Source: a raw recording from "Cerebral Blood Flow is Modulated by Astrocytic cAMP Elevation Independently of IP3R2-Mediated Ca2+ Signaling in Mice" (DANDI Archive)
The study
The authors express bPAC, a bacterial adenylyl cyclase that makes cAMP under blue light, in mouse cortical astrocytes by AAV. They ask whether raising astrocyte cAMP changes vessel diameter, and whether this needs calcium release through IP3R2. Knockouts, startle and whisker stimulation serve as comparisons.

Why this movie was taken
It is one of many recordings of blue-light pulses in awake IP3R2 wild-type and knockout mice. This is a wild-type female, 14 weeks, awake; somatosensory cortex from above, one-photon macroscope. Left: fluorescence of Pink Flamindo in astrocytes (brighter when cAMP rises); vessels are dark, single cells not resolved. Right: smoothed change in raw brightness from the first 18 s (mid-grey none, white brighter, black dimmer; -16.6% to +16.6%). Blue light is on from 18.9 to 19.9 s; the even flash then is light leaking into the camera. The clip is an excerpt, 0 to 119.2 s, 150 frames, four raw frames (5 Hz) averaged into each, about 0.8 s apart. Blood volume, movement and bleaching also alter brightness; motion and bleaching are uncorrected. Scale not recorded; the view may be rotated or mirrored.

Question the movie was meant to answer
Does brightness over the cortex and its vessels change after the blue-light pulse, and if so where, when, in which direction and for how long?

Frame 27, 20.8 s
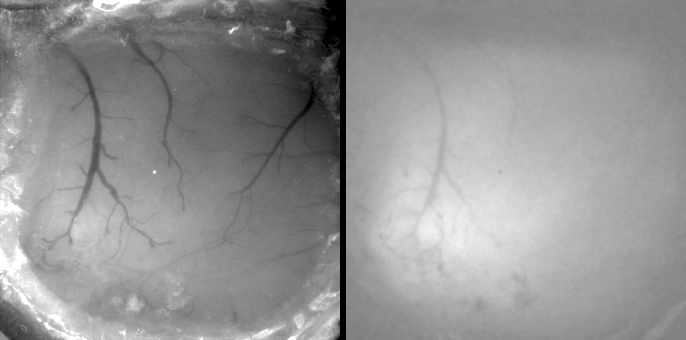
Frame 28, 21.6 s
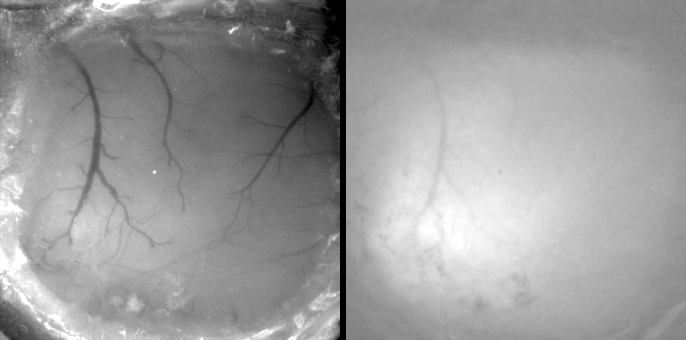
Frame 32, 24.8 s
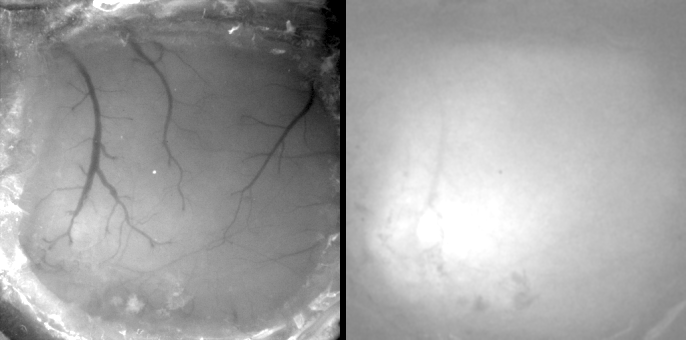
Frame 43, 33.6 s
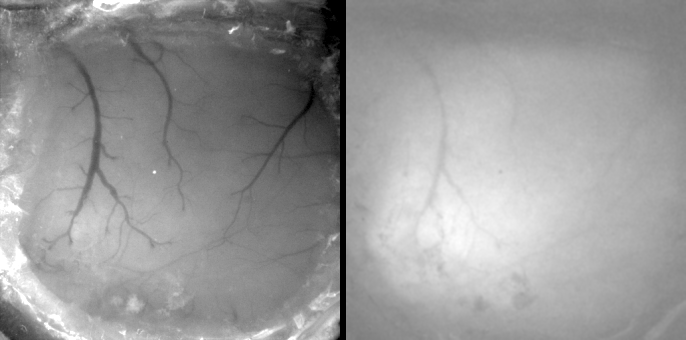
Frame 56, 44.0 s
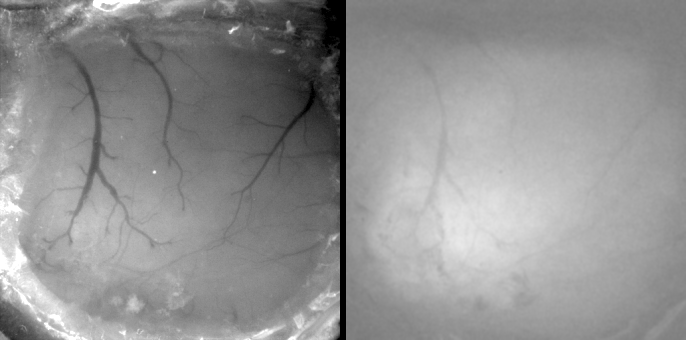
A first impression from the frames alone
Vessel darkening separates from the astrocyte signal: present early, absent while the cortex is still bright. The largest vessel is darker than the brightened cortex at 20.8 to 23.2 s and again at 27.2, 30.4 and 33.6 s. At 36.8 and 40.8 s the trace is gone, or faintly light at 40.8 s, although the patch is still about 16% above baseline; it returns at 44.0 s. The notes explain the dark trace mainly by vessels lacking reporter. That alone predicts vessel contrast that scales with the cortical signal, and this does not. Light crossing a vessel after scattering from labelled tissue should also rise by nearly the same percentage as the tissue. Part of the early darkening may therefore be extra haemoglobin absorption, meaning a small, transient rise in vessel blood volume in the first 15 s or so, hidden under the reporter rise. The notes' width limit of about 2% leaves room for a small dilation or a haemoglobin change. The pre-pulse swings mean one trial cannot tie this to the pulse.

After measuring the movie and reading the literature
Vessel flicker rides on a slow reporter effect
After a light pulse that raises cAMP in astrocytes, the main brain-surface vessels brighten about 1% less than the tissue beside them while the reporter glows, and in this recording the largest vessel's dark trace comes and goes because it also flickers by about 1% every 4 to 5 seconds, as it did before the pulse.

The first reader saw the largest vessel stand out dark against brightened cortex after the blue pulse, vanish at 36.8-40.8 s while the cortex stayed bright, and return at 44 s. The pixels confirm those frames: the vessel-to-tissue ratio is -0.9 to -1.5% early, +0.33 and +0.56% at 36.8 and 40.8 s, and -1.01% at 44.0 s. Changing the ring size does not alter this, and the mask moved onto plain tissue shows nothing.

The frames between change the story. The trace is strong at 38.4 s and nearly gone at 28.0 s. The vessel flickers every 4-5 s, and did so before the pulse with peaks as large as those that erased the trace. The flicker is shared with other vessels and tissue, as haemoglobin absorption at 560 nm would give. So haemoglobin does explain why the large vessel departs from the reporter, as the reader suspected, but not as a response to the pulse. Vasomotion is the likely cause; aliasing in the averaged excerpt is untested.

Beneath it lies a slow dip, above one pre-pulse SD in 11 of 13 vessel traces from six movies, both knockouts included. In the quieter middle and right vessels it weakens but never reaches zero at 36.8 or 40.8 s, and their response stays 0.77-0.81 of the tissue's from 21 to 52 s. Three of three non-vascular marks dip with the reporter's time course, r -0.96 to -0.98. Dilution by unlabelled light therefore occurs in these images; that it is the cause in vessels is inferred, and a single-offset model is too crude.

Evidence against a pure reporter effect must be stated. When the early period is predicted only from data before the pulse and after 45 s, an extra -0.4 to -0.6% dip remains in three of six main vessels, two of them recordings of this same vessel and one a knockout. Two others show almost none and one knockout shows the opposite, +1.25%. Neighbouring vessels in the main movie do not share it. The response ratio also drifts over time in three movies. Trunk width does not change in the main movie. An early blood-volume rise is thus neither established nor excluded, and one pulse per movie without unexpressing controls cannot decide.

The source paper could not be read; its title claims altered blood flow with astrocytic cAMP. Vessel-shadow imaging of vasomotion against astrocyte fluorescence is in print (PMC11023696). What remains is an ordinary mixture, and a caution: single-channel vessel contrast here should not be read as blood volume.

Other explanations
1. Early pulse-evoked blood-volume rise on top of the reporter effect. For: trough depth +8-9%; extra early dip in the held-out test in 3 of 6 main vessels, including both recordings of this vessel. Against: no width change in the main movie; 2 of 6 near zero and 1 of 6 strongly opposite, and neighbouring vessels do not share it; in the whole-trace fit the 20.8-34.4 s residual averages +0.01 +/- 0.03 over 6 movies, though that fit can absorb a reporter-shaped vascular signal; the main-movie dip is already -1.6% at 20.8 s, about a second after the light. About 0.12.

2. Small delayed darkening: 28.8-35.2 s residual -0.12 +/- 0.05, one of five windows tried, uncorrected. About 0.04, overlapping with 1.

3. Movement, focus or behaviour: drift at most 0.11 px in the main movie. Events at 88 and 108 s may be behaviour. About 0.03 for the listed frames.

4. Direct blue-light vasodilation, known in naive mice: same evidence as 1, not separable without no-bPAC movies.

5. Display clipping: confined to the patch. Rejected.

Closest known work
Nearest opened: PMC11023696, Plastic vasomotion entrainment, eLife 2024. Same: wide-field fluorescence in awake mice, vessels as dark "shadows" in astrocyte fluorescent-protein images, dilation read as a fall in brightness, vasomotion near 0.25 Hz. Differs: visually entrained, no bPAC, no cAMP reporter. Left as new: only the case itself, a slow dip that follows a cAMP reporter beneath that flicker.

PMC10487464 (opened): optogenetic Gq and calcium in astrocytes, vessel diameter through thinned skull with plasma mScarlet, no noticeable arteriole change; warns that blue light itself may alter flow. Differs: calcium and not cAMP.

PMC6981284 (opened): Pink Flamindo in cortical astrocytes in vivo, two-photon. No vessel analysis in the passages read.

PMC5290324 (abstract only): light alone dilates vessels in naive mice.

PMC4468581 (abstract only): astrocyte ChR2 stimulation raises blood flow within about a second.

PMC12361817 (abstract only): vasomotion at 0.05-0.25 Hz in awake mouse brain.

PMC5759369 (abstract only): haemoglobin absorption distorts wide-field fluorescence and needs correction.

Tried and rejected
First registration attempt failed on a software error; repeated in a check. Width fits: no change in the main movie; the second recording shows about +2% at 26-42 s, within its pre-pulse range of -3.4 to +2.6%. Whole-trace regression found no early excess, but the held-out version did in 3 of 6 main vessels, so the first null is not decisive. Phase-locking of the flicker to the pulse: the two recordings of this vessel do not correlate afterwards (r 0.07). Residual at 20.8-24 s: +0.29 +/- 0.22, inconsistent. In the second recording the "middle vessel" mask also took in the fixed bright spot, so that trace is contaminated and should carry no weight. Aliasing of breathing or heartbeat: not testable, since the excerpt averages 5 Hz frames to 1.25 Hz. Averaging could shape the flicker's apparent period but cannot make a vessel-only signal or the slow dip: the mask moved onto tissue shows neither.

